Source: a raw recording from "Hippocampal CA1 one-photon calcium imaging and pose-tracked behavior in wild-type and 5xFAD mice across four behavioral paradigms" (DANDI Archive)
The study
The authors imaged dorsal hippocampal CA1 through a GRIN lens with a head-mounted miniscope in freely moving wild-type and 5xFAD (Alzheimer's model) mice, in open fields and a contextual fear task. Some received saline or the NMDA-receptor blocker MK-801. The collection is for asking how CA1 cells represent place, movement, objects and context across days, genotypes and treatments.

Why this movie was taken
It is one recording of many, not chosen for its content. Wild-type female F41, 12 months old, explores a round 98 cm arena on day 1 of 3, before any injection (assigned to MK-801 on day 2). Virally expressed GCaMP6s brightens as calcium rises in active neurons. Left: fluorescence, fixed contrast. Right: local dF/F above each pixel's 30th percentile, diffuse background removed, black 0 to white +51.6%; field-wide changes show only on the left. The 59.43 s clip starts 651 s into the session; 178 frames, each averaging 10 (about 0.34 s). Pixels 2.53 µm; motion-corrected, lossy compression. Speed was 7 cm/s at 0-2 s, 9 at 38-40 s, 4 at 40-44 s, otherwise 1-2; by the wall until 1.3 s, then middle zone.

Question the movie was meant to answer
Which spots in the field change in brightness, when, and does this relate to the mouse's movement or position?

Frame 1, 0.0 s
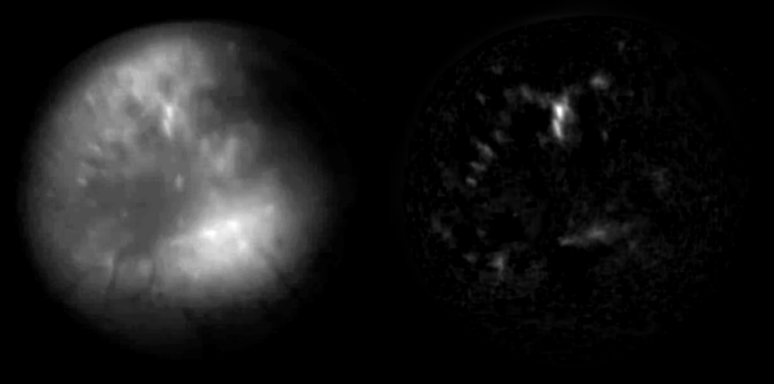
Pyramidal neurons of dorsal CA1 are being filmed through a GRIN lens while the mouse explores. When such a cell fires, particularly in bursts, calcium enters through voltage-gated channels and binds GCaMP6s, which brightens within a few hundred milliseconds and fades over a second or more, so each flash is a slow, smoothed record of spiking. In other work, many CA1 cells fire in particular places, and theta-paced firing during running gives way to synchronous sharp-wave ripple bursts at rest. This untreated, wild-type recording can show which cells become active as the mouse leaves the wall, slows and later moves again.

At present the mouse is moving along the wall at about 7 cm/s and activity is sparse. Two adjoining elongated spots stand far above their own baselines, probably two neighbouring neurons or one cell divided by an overlying shadow. A row of smaller, weaker spots to one side suggests several modestly active cells, or calcium still decaying from earlier firing. The broad bright patch in raw fluorescence is mostly absent from dF/F, so it is largely steady background from expression, out-of-focus cells and neuropil; only a faint streak there is raised. Dark branching lines are probably blood vessels absorbing light. One frame cannot establish place or speed tuning.

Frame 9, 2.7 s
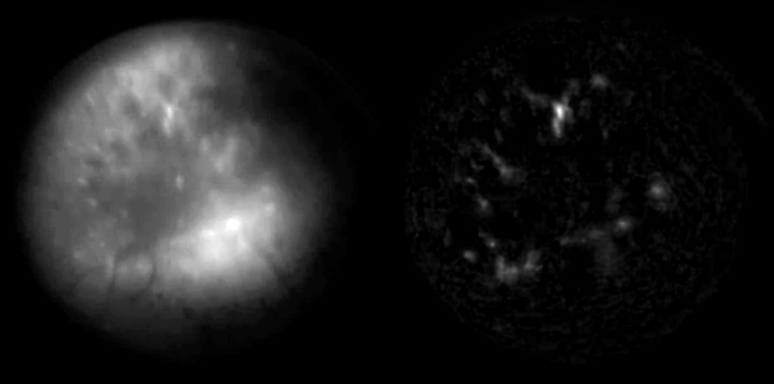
Activity is passing from one small set of CA1 neurons to another as the mouse leaves the wall and slows. Two compact spots, one at the end of the faint streak and one beyond it, rise by 1.0 s, while she is still moving by the wall, then stay raised to 2.7 s. The fast rise and long hold fit a burst of spikes followed by slow GCaMP6s decay, perhaps with some continued firing.

After she enters the middle zone, an elongated signal emerges near the side row from 1.7 s, and a patch beside the vessels strengthens and spreads by 2.4 s, while several of the row's earlier spots fade. The new signals could be neighbouring cells joining in, although slight tissue shift could also alter such irregular, elongated shapes.

The brightest pair dims only gradually, the lower half more, which slightly favours two cells over one split by a shadow. Position and speed change almost together here, so neither can be credited with the turnover.

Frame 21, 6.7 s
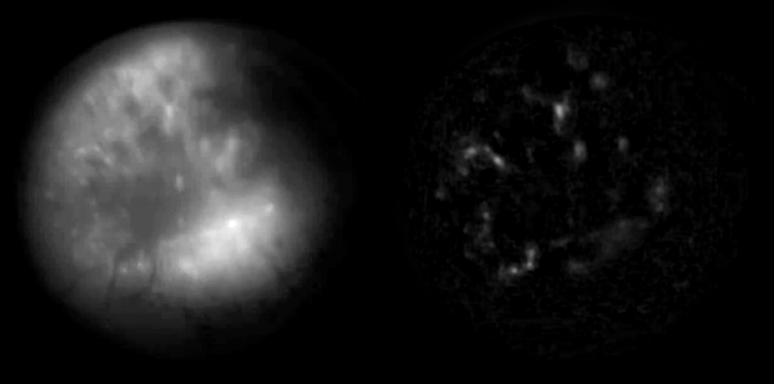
CA1 activity keeps turning over while the mouse creeps through the middle zone at 1-2 cm/s, so a change of running speed is not needed to bring new cells in. The elongated signal and the patch beside the vessels both strengthen to about 4.0 s, then dim slowly. The patch resolves into an L of brighter spots, probably several adjacent neurons, and a curved signal joins the elongated one. Because they brighten in place, and the elongated one also stands out in raw fluorescence, real calcium entry is now likelier than tissue shift.

A diffuse patch near the field edge rises by 4.0 s and fades, probably from out-of-focus cells or neuropil. Two separate compact spots become clear together at 6.0 s and persist, suggesting two neurons recruited nearly together. A ripple burst or shared place input could do this, as could chance.

The brightest pair is still fading, slowly enough to suggest some continued firing rather than decay after one burst.

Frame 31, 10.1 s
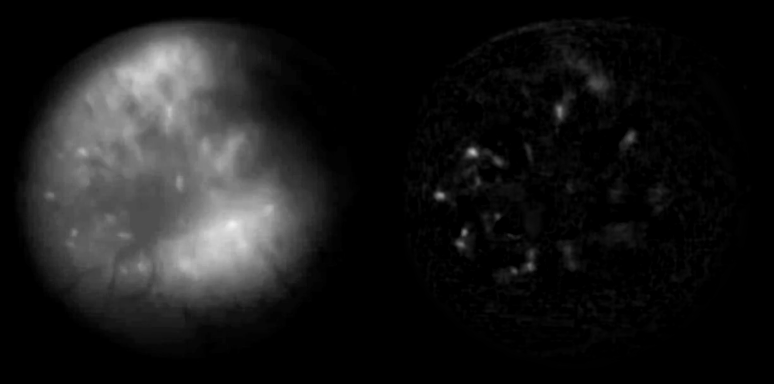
Several CA1 neurons are recruited almost together at about 7.4-7.7 s while the mouse creeps at 1-2 cm/s in the middle zone. The clearest is a slender cell between the curved group and the brightest central spot: barely raised at 6.7 s, bright by 7.4-7.7 s, then fading to a trace by 10.1 s. That fast rise, with a fall to half in under two seconds, fits one burst of spikes followed by calcium clearance and slow GCaMP6s unbinding.

In the same frames one end of the curved group jumps, forming a compact peak by 8.7 s, the fading L beside the vessels brightens again, and a small cell between them appears and holds, suggesting repeated firing. The tissue moved by less than a micrometre, far too little to cause these rises, so shared input is plausible; a ripple or overlapping place input could supply it, and so could chance. The curved group's elongated partner dims meanwhile, so at least two cells contribute there.

By 10.1 s another compact cell near the side edge is newly bright, also in raw fluorescence. The field rim brightens then too, which leaves the diffuse patches that change with it uncertain.

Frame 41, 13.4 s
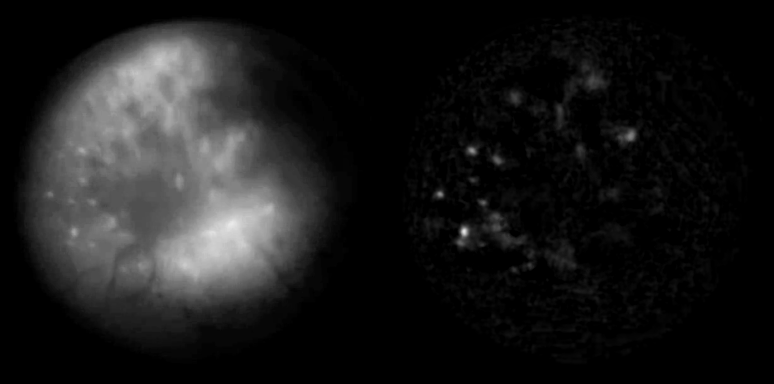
CA1 neurons keep handing activity on in small groups while the mouse still creeps at 1-2 cm/s, and cells that fired a few seconds ago now fire again. The oval cell on the far side of the slender cell, one of the two spots bright at about 6 s, is dark at 10.7 s, clear at 11.1 s and dimming by 12.4 s, as expected for a second brief burst followed by slow GCaMP6s decay. Two small spots between the curved group and the vessels strengthen by about 11.1 s and then fade, and a more diffuse signal nearer the field's edge peaks at about 11.4 s, probably a deeper, out-of-focus cell. These near-simultaneous rises far exceed what the sub-micrometre tissue movement then could produce.

At 12.1-12.4 s the small side-row cell that appeared at 7.7 s climbs again, roughly doubling by 13.4 s, also in raw fluorescence, while its immediate neighbour does not follow. That argues for its own repeated firing. A hazy patch beside the vessels appears at the same time as the L fades; neuropil, defocused cells or a slight focus change could explain it.

The side-edge cell outlasts the rim brightening, which supports real activity there.

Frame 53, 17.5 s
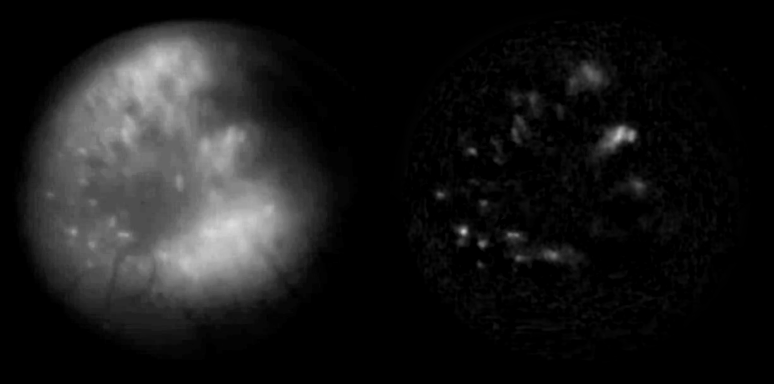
CA1 activity now shifts toward a cluster on the far side of the field from the side row, still while the mouse creeps at 1-2 cm/s. A compact spot there, steady until 14.8 s, gains a second peak by 16.1 s and then a diffuse tail, becoming a bright streak by 17.5 s that also shows in raw fluorescence. A spike spreads through one cell in milliseconds, so this two-second growth more likely reflects adjacent, partly defocused neurons joining in, with sustained firing.

Near the vessels, a flattened cell appears at 14.8 s and a small neighbour of the bright side-row cell at 15.4 s; both persist. The haze there thins as they sharpen and the vessel outline changes, so a slight focus or tissue shift could contribute. Beyond the curved group an elongated cell brightens at 15.4 s, then dims.

The bright side-row cell goes on brightening to about 15 s, some three seconds after its climb began, and has lost only a little by 17.5 s, which supports repeated firing. None of these onsets follows a recorded speed change.

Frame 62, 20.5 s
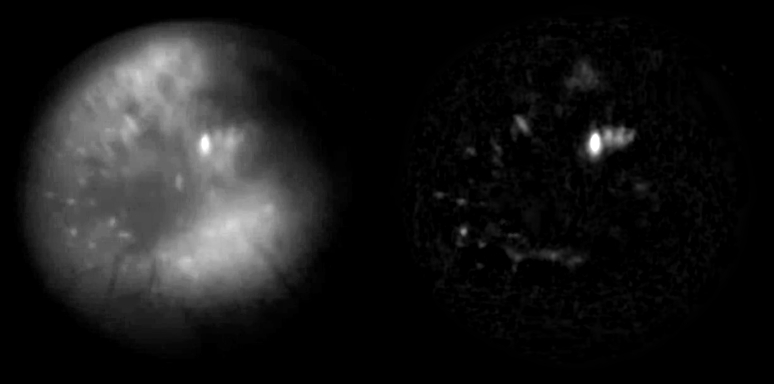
One CA1 neuron now fires far more strongly than its neighbours, at the near end of the bright cluster, while the mouse still creeps at 1-2 cm/s. A faint patch there strengthens by 18.8 s, sharpens into a compact oval by 19.5 s and reaches the dF/F display ceiling by 20.1 s, so its true peak is hidden; it is also very bright in raw fluorescence. A climb lasting over a second suggests several spike bursts adding calcium faster than it is cleared. A place-related burst is possible, but position is too coarsely known to test that.

The cluster's older spots dim slightly and resolve into separate peaks as this cell rises, supporting the earlier view that the streak contained several neurons.

Elsewhere, the elongated cell that appeared beyond the curved group at 15.4 s sharpens by 18.5 s without brightening, and a small cell beside the side-edge one appears by about 18.8 s and persists. The flattened cell near the vessels fades, while the bright side-row cell declines only slowly.

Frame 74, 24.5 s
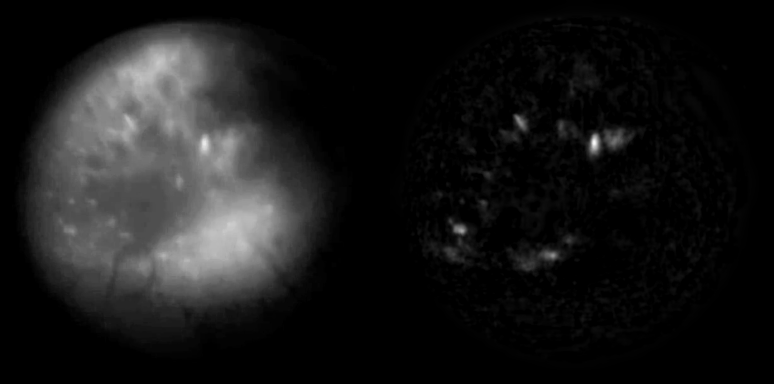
The strongly firing CA1 neuron is now winding down while the mouse still creeps at 1-2 cm/s. Its raw fluorescence peaks at about 20.5 s and falls to half some three seconds later, and the saturated core in dF/F shrinks away by 24.2 s, though it is still the brightest cell at 24.5 s. Calcium clearance and slow GCaMP6s unbinding probably dominate after the bursting; the slow decline also leaves room for some further spikes. The adjoining cluster dims less and persists, as expected if its neurons fire separately.

As it fades, the elongated cell of the curved group fires: it roughly triples in dF/F between 20.1 and 21.8 s, also in raw fluorescence, then dims by 24.5 s. Within about a second of that, a small cell between the side row and the curved group appears, the side-row signal broadens and the thin band near the vessels becomes a patch with a compact peak, so shared recruitment is possible. The vessels sharpen slightly as the diffuse signals change, so a small focus shift may contribute to those.

A diffuse patch emerging by 23.8 s between the curved group and the strong cell is probably defocused cells or neuropil, as the haze near the field's edge fades.

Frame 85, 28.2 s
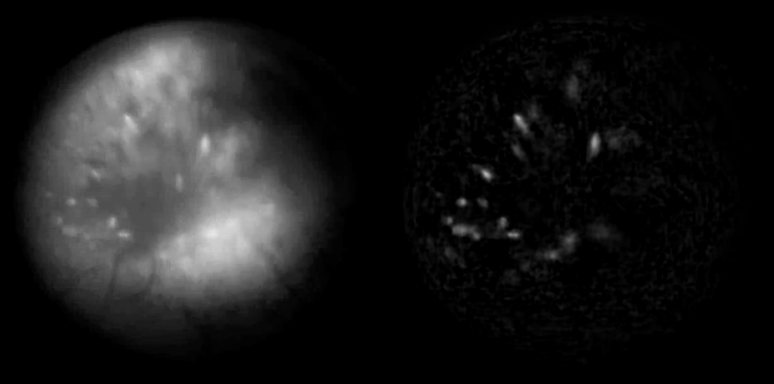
CA1 neurons on the side-row half of the field join in stepwise while the mouse still creeps at 1-2 cm/s, and several of them have fired before. Two adjoining spots between the side row and the vessels are absent at 25.2 s and clear by 25.9 s: the flattened cell last bright at about 15 s, now bursting again from the dark, and a hazier neighbour. They also show in raw fluorescence while their other neighbours hold steady, which favours local firing over tissue shift. The flattened one then dims, as expected after a brief burst.

Between the side row and the curved group, the small cell that was weakly active at 21-22 s brightens again by 26.9 s and sharpens into a bright oval by 27.5 s. Two small cells below it then strengthen, the side-row signal extends into a neighbour, and the curved group's elongated cell brightens beside a slender partner. Shared input could recruit them nearly together, but diffuse patches change at the same time, so slight focus shift may contribute to those.

The strong cell and its adjoining cluster keep fading slowly, consistent with waning spiking and calcium clearance.

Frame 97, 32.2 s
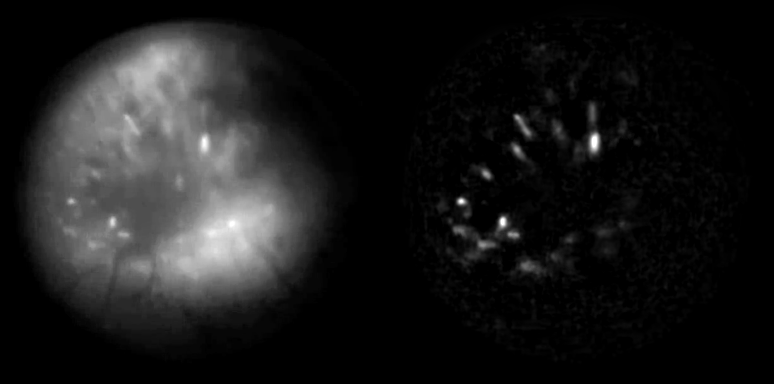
Many CA1 neurons now fire within little more than a second while the mouse still creeps at 1-2 cm/s, and the strong cell bursts again among them. From 28.2 to 29.5 s two small cells beside the side row, the spot beside the flattened cell, a patch near the vessels and the far end of the curved group's elongated signal all climb, also in raw fluorescence. The strong cell follows, jumping to the dF/F ceiling between 29.5 and 30.2 s, and the flattened cell rises with it. Tissue movement is under half a micrometre, so this clustering is not a shift. Shared input, whether place-related or from ripples, is likely, although the spread over a second fits several bursts better than one brief ripple.

The strong cell's rise is faster than its first climb, so probably a concentrated burst; slow GCaMP6s decay and perhaps further spikes keep it very bright to 32.2 s. Its adjoining cluster stays weak, so recruitment is selective.

The elongated signal lengthens and brightens to about 29.5 s, as if a second cell or a dendrite in line with it joined, then dims, while its slender partner weakens and returns by 32.2 s. Diffuse signals appearing near the strong cell at 32.2 s could partly reflect focus shift.

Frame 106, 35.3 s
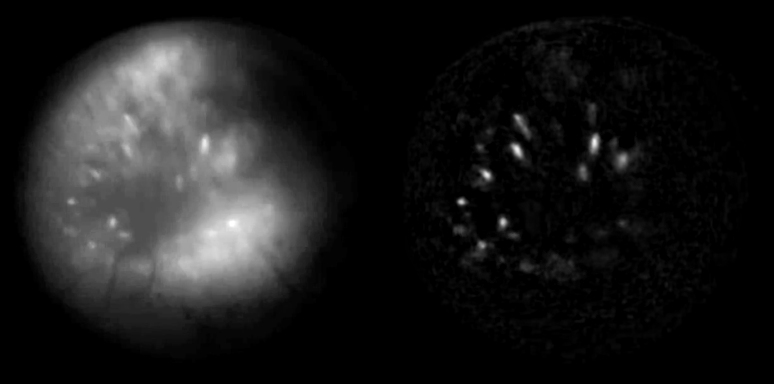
Activity now spreads to the neighbourhood of the strong CA1 neuron as that neuron winds down from its second burst, while the mouse still creeps at 1-2 cm/s. The strong cell dims gradually to 35.3 s, as calcium clearance and slow GCaMP6s unbinding outweigh any further spiking.

On the side facing the side row, a diffuse signal is clear by 32.9 s, gains a compact peak by 33.2 s and then shrinks to a small oval, probably one cell's burst with neuropil or defocused neighbours around it. On the opposite side, a weak haze gives way to a stronger patch between 34.2 and 34.9 s, also in raw fluorescence. These separate onsets argue against scattered light from the fading strong cell.

Away from it, the oval cell between the side row and the curved group bursts again, more than doubling from 31.9 s to a bright peak at about 33.7 s. The slender partner of the curved group's elongated cell also brightens by 33.2 s and holds, suggesting repeated firing, while the bright cell near the vessels and its flattened neighbour fade. The field rim flickers, so slight tissue shift may contribute to the diffuse changes.

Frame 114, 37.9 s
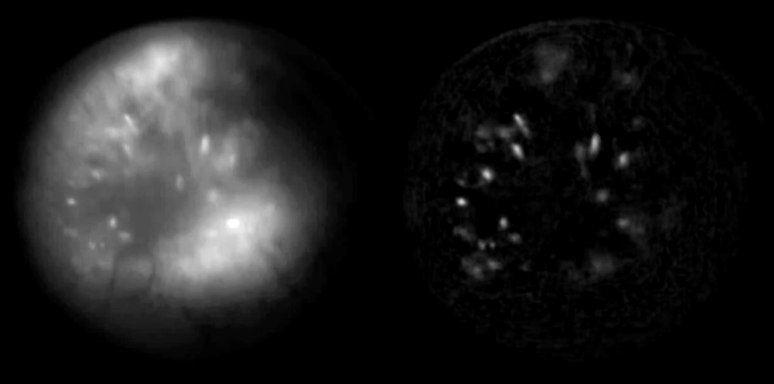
Activity reshuffles across several parts of CA1 while the mouse still creeps at 1-2 cm/s, just before the speed-up recorded from 38 s. The curved group's elongated cell fires first, nearly doubling from 34.9 s to its brightest dF/F at about 36.6 s, also in raw fluorescence, while its slender partner keeps dimming. The small oval beside the strong cell fades, and at 36.9 s an elongated signal appears between it and the strong cell, where a brief burst was seen at 6 and 11 s, so the same neuron has probably fired again. A two-lobed haze beside the curved group emerges at the same time, a peak near the vessels begins to climb, and a compact spot between the strong cell and the broad bright patch appears at 37.6 s, also in raw fluorescence.

Raw fluorescence starts to rise across the whole field at about 37.6 s, so activity in many out-of-focus cells and neuropil may be building. The field rim and vessel outline change over the same seconds, leaving a slight focus shift possible for the diffuse patches.

The onsets up to 37 s precede the run. Those at 37.6 s come too close to the 38 s boundary of the two-second speed averages to exclude its very start.

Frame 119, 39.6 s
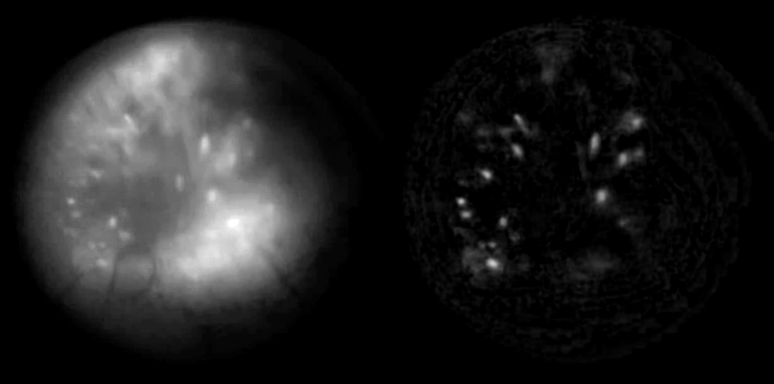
CA1 brightens both field-wide and in several single cells as the mouse speeds up to about 9 cm/s, the first running in this clip since its start. Raw fluorescence across the whole field, which dF/F removes, climbs by about a tenth between 37.3 and 39.6 s. Summed calcium in neuropil and out-of-focus cells probably rises with the run; head movement could add to it, but the vessels do not visibly blur.

The compact cell between the strong neuron and the broad bright patch, already weakly raised, jumps by 38.6 s and holds to 39.6 s, also in raw fluorescence. This is a firing neuron, probably bursting repeatedly. A small neighbour of the side-edge cell becomes clear at 38.6 s and persists.

A compact peak near the vessels continues the climb it began before 38 s, a patch beyond the strong cell's cluster strengthens from 38.9 s, and a weaker signal emerges beside the cluster by 39.6 s. These staggered onsets could be cells recruited in turn along the path, but speed and position change together.

Meanwhile the strong cell and the two-lobed haze fade in dF/F, so the single-cell response to running is selective even though the background rises.

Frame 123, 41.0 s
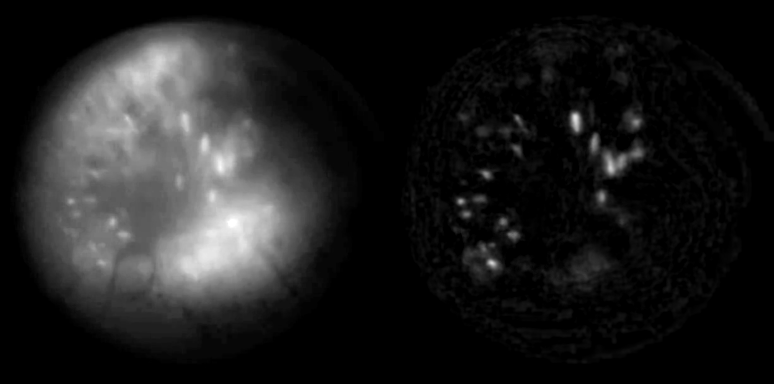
Two CA1 neurons near the strong cell begin firing almost together as the run ends and the mouse slows from about 9 to 4 cm/s. One, an oval cell, and the other, a signal between the strong cell and the compact cell, are faint at 40.0 s. The oval climbs to 41.0 s; the other jumps to a peak by about 40.6 s and levels off. Both brighten in raw fluorescence while the strong cell keeps its place and shape, which favours calcium entry over tissue shift. The second signal starts diffuse and gains an elongated peak within a V of weaker light, so defocused neighbours or neuropil may add to it.

The oval's climb over about a second suggests repeated bursts; a single sharp-wave ripple is usually too brief to explain it fully. Overlapping place fields could give the shared onset, as could input linked to slowing, but speed and position still change together.

The field-wide rise in raw fluorescence also peaks here, at about 40.6 s, some 14% above its level before the run. Two smaller cells, near the vessels and beside the side row, strengthen from 40.6 s, while the curved group and compact cell dim, so recruitment remains selective.

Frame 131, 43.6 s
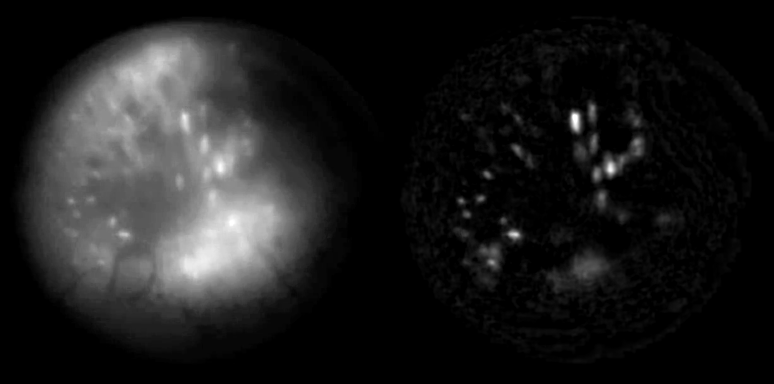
The oval CA1 neuron near the strong cell pauses after its first burst while the mouse moves at about 4 cm/s. It reaches the dF/F ceiling by about 42.0 s and still looks very bright at 43.6 s, but its less saturated raw fluorescence falls by about a quarter between those times. Clearance is therefore outpacing new calcium entry, with slow GCaMP6s unbinding prolonging the signal. The neuron that began rising with it has dimmed too.

A flattened cell near the vessels strengthens from 41.3 s, peaks at about 42.0-42.3 s and declines, fitting a shorter burst. In the curved group, a haze at 41.3 s sharpens into a slender signal, at the site of the slender cell active at 7.5 s, then weakens.

By 43.3-43.6 s activity builds again around the strong cell: the dimmed second neuron sharpens into a compact peak, a small spot appears beside it, and a slender signal emerges near the oval. Near-simultaneous rises in three separate places suggest shared local input, although the vessel outline also sharpens, so a focus shift may contribute. The diffuse rise within the broad patch is probably neuropil or defocused cells.

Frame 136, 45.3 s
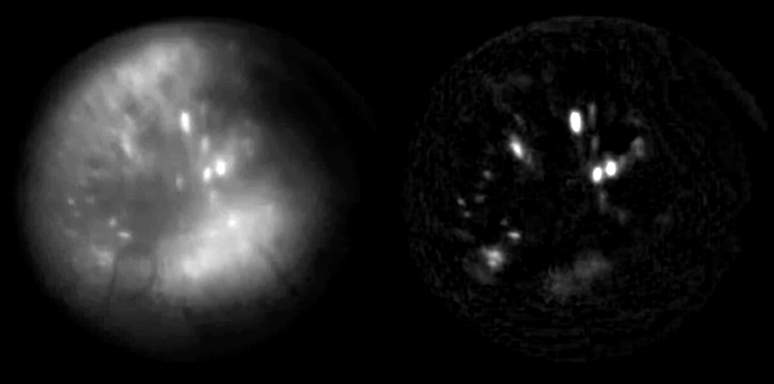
Firing concentrates in a few CA1 neurons as the mouse slows from about 4 back to 1-2 cm/s around 44 s. Two touching neurons between the oval cell and the broad bright patch climb in sequence: one reaches the dF/F ceiling by about 44.3 s, the other by 45.0 s. The first is the neuron that began firing with the oval at 40.3 s, now in a second and larger burst; the other was nearly dark until 43 s. Both sharpen in raw fluorescence without moving, so calcium entry is now likelier than a focus shift.

The oval cell fires again with them. Its dF/F stays saturated, but its raw fluorescence rebounds from 43.6 s to a plateau by 45.0 s that is higher than its first peak. Shared input or overlapping place fields could drive these near-joint bursts; one brief ripple would not easily explain climbs lasting a second or more.

In the curved group, the partner cell brightens steadily from 44.0 s, while the older elongated cell beside it stays weak, so firing there is cell-specific.

The flattened cell and several side-row cells dim, so slowing does not recruit everyone. The patch beside the vessels strengthens too, but the vessel outline changes there, leaving a focus shift possible.

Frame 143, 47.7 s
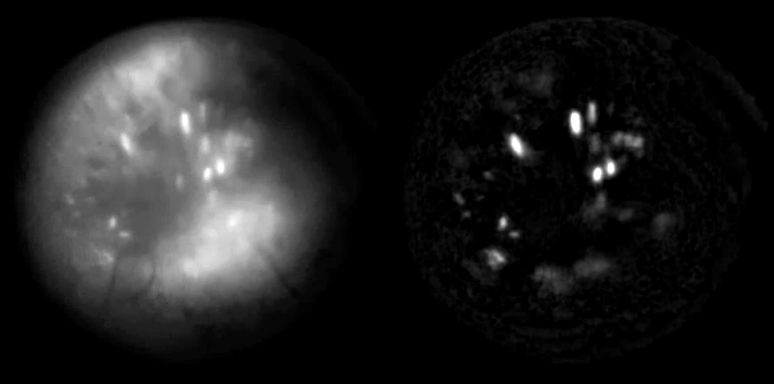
The CA1 neurons that burst together a moment ago now wind down, while others join in as the mouse creeps at 1-2 cm/s. In raw fluorescence the touching neuron nearer the cluster falls by about 40% between 45.7 and 47.7 s, and its partner and the oval cell also decline from about 46 s, though both still sit at the dF/F ceiling. Their bursts have thus probably slackened at nearly the same time, with calcium clearance faster in one cell or further spikes in the other two.

The curved group's partner cell behaves differently, climbing to the ceiling by about 46.3 s and continuing to rise in raw fluorescence to about 47.3 s, suggesting repeated bursts; its steady growth after the run ended makes running an unnecessary trigger.

From 47.0 s the cluster brightens as a row of adjoining spots, probably several neurons. A small cell beside the flattened one climbs steeply to 47.7 s while that neighbour stays modest, and a slender neighbour of the oval cell strengthens from 47.3 s. These onsets fall within about half a second, so shared input is possible.

Hazy patches emerging within and beyond the broad bright area from 46.0 s are probably neuropil or defocused cells, though slight focus shift could contribute.

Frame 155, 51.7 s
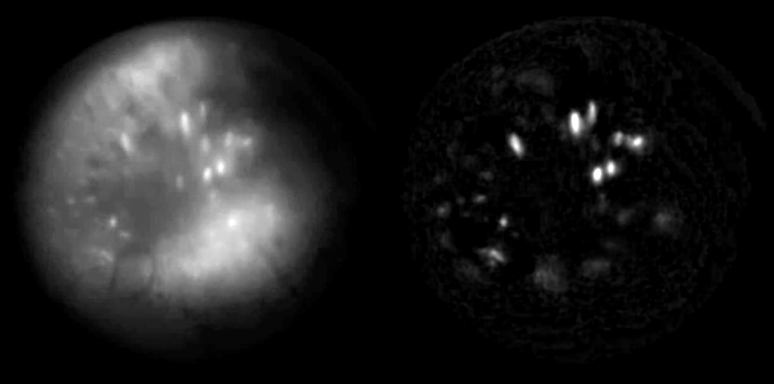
Fading CA1 neurons now overlap with new recruitment while the mouse creeps at 1-2 cm/s, so the later onsets need no speed change. The far end of the cluster climbs to the dF/F ceiling by about 50 s and outshines its neighbours, supporting separate cells within that row. A small cell between the side row and the bright cell near the vessels appears at 49.7 s, then dims, as after a short burst.

At 51.0 s three cells step up in one frame: the slender neighbour of the oval cell, a signal in the gap between them, and the touching neuron farther from the cluster. The last is at the dF/F ceiling and shows the step only in raw fluorescence, after falling by about a third from its peak. The oval cell does not rise and the tissue does not move, so spread light or a shift cannot explain it; shared input is plausible, and a brief event such as a ripple is possible.

The oval cell stays saturated in dF/F, yet its raw fluorescence falls by about a quarter over this interval, so its firing is waning. The other touching neuron levels off after its fall, perhaps with occasional spikes. The curved group's partner cell declines gradually, and the hazy patches mostly weaken.

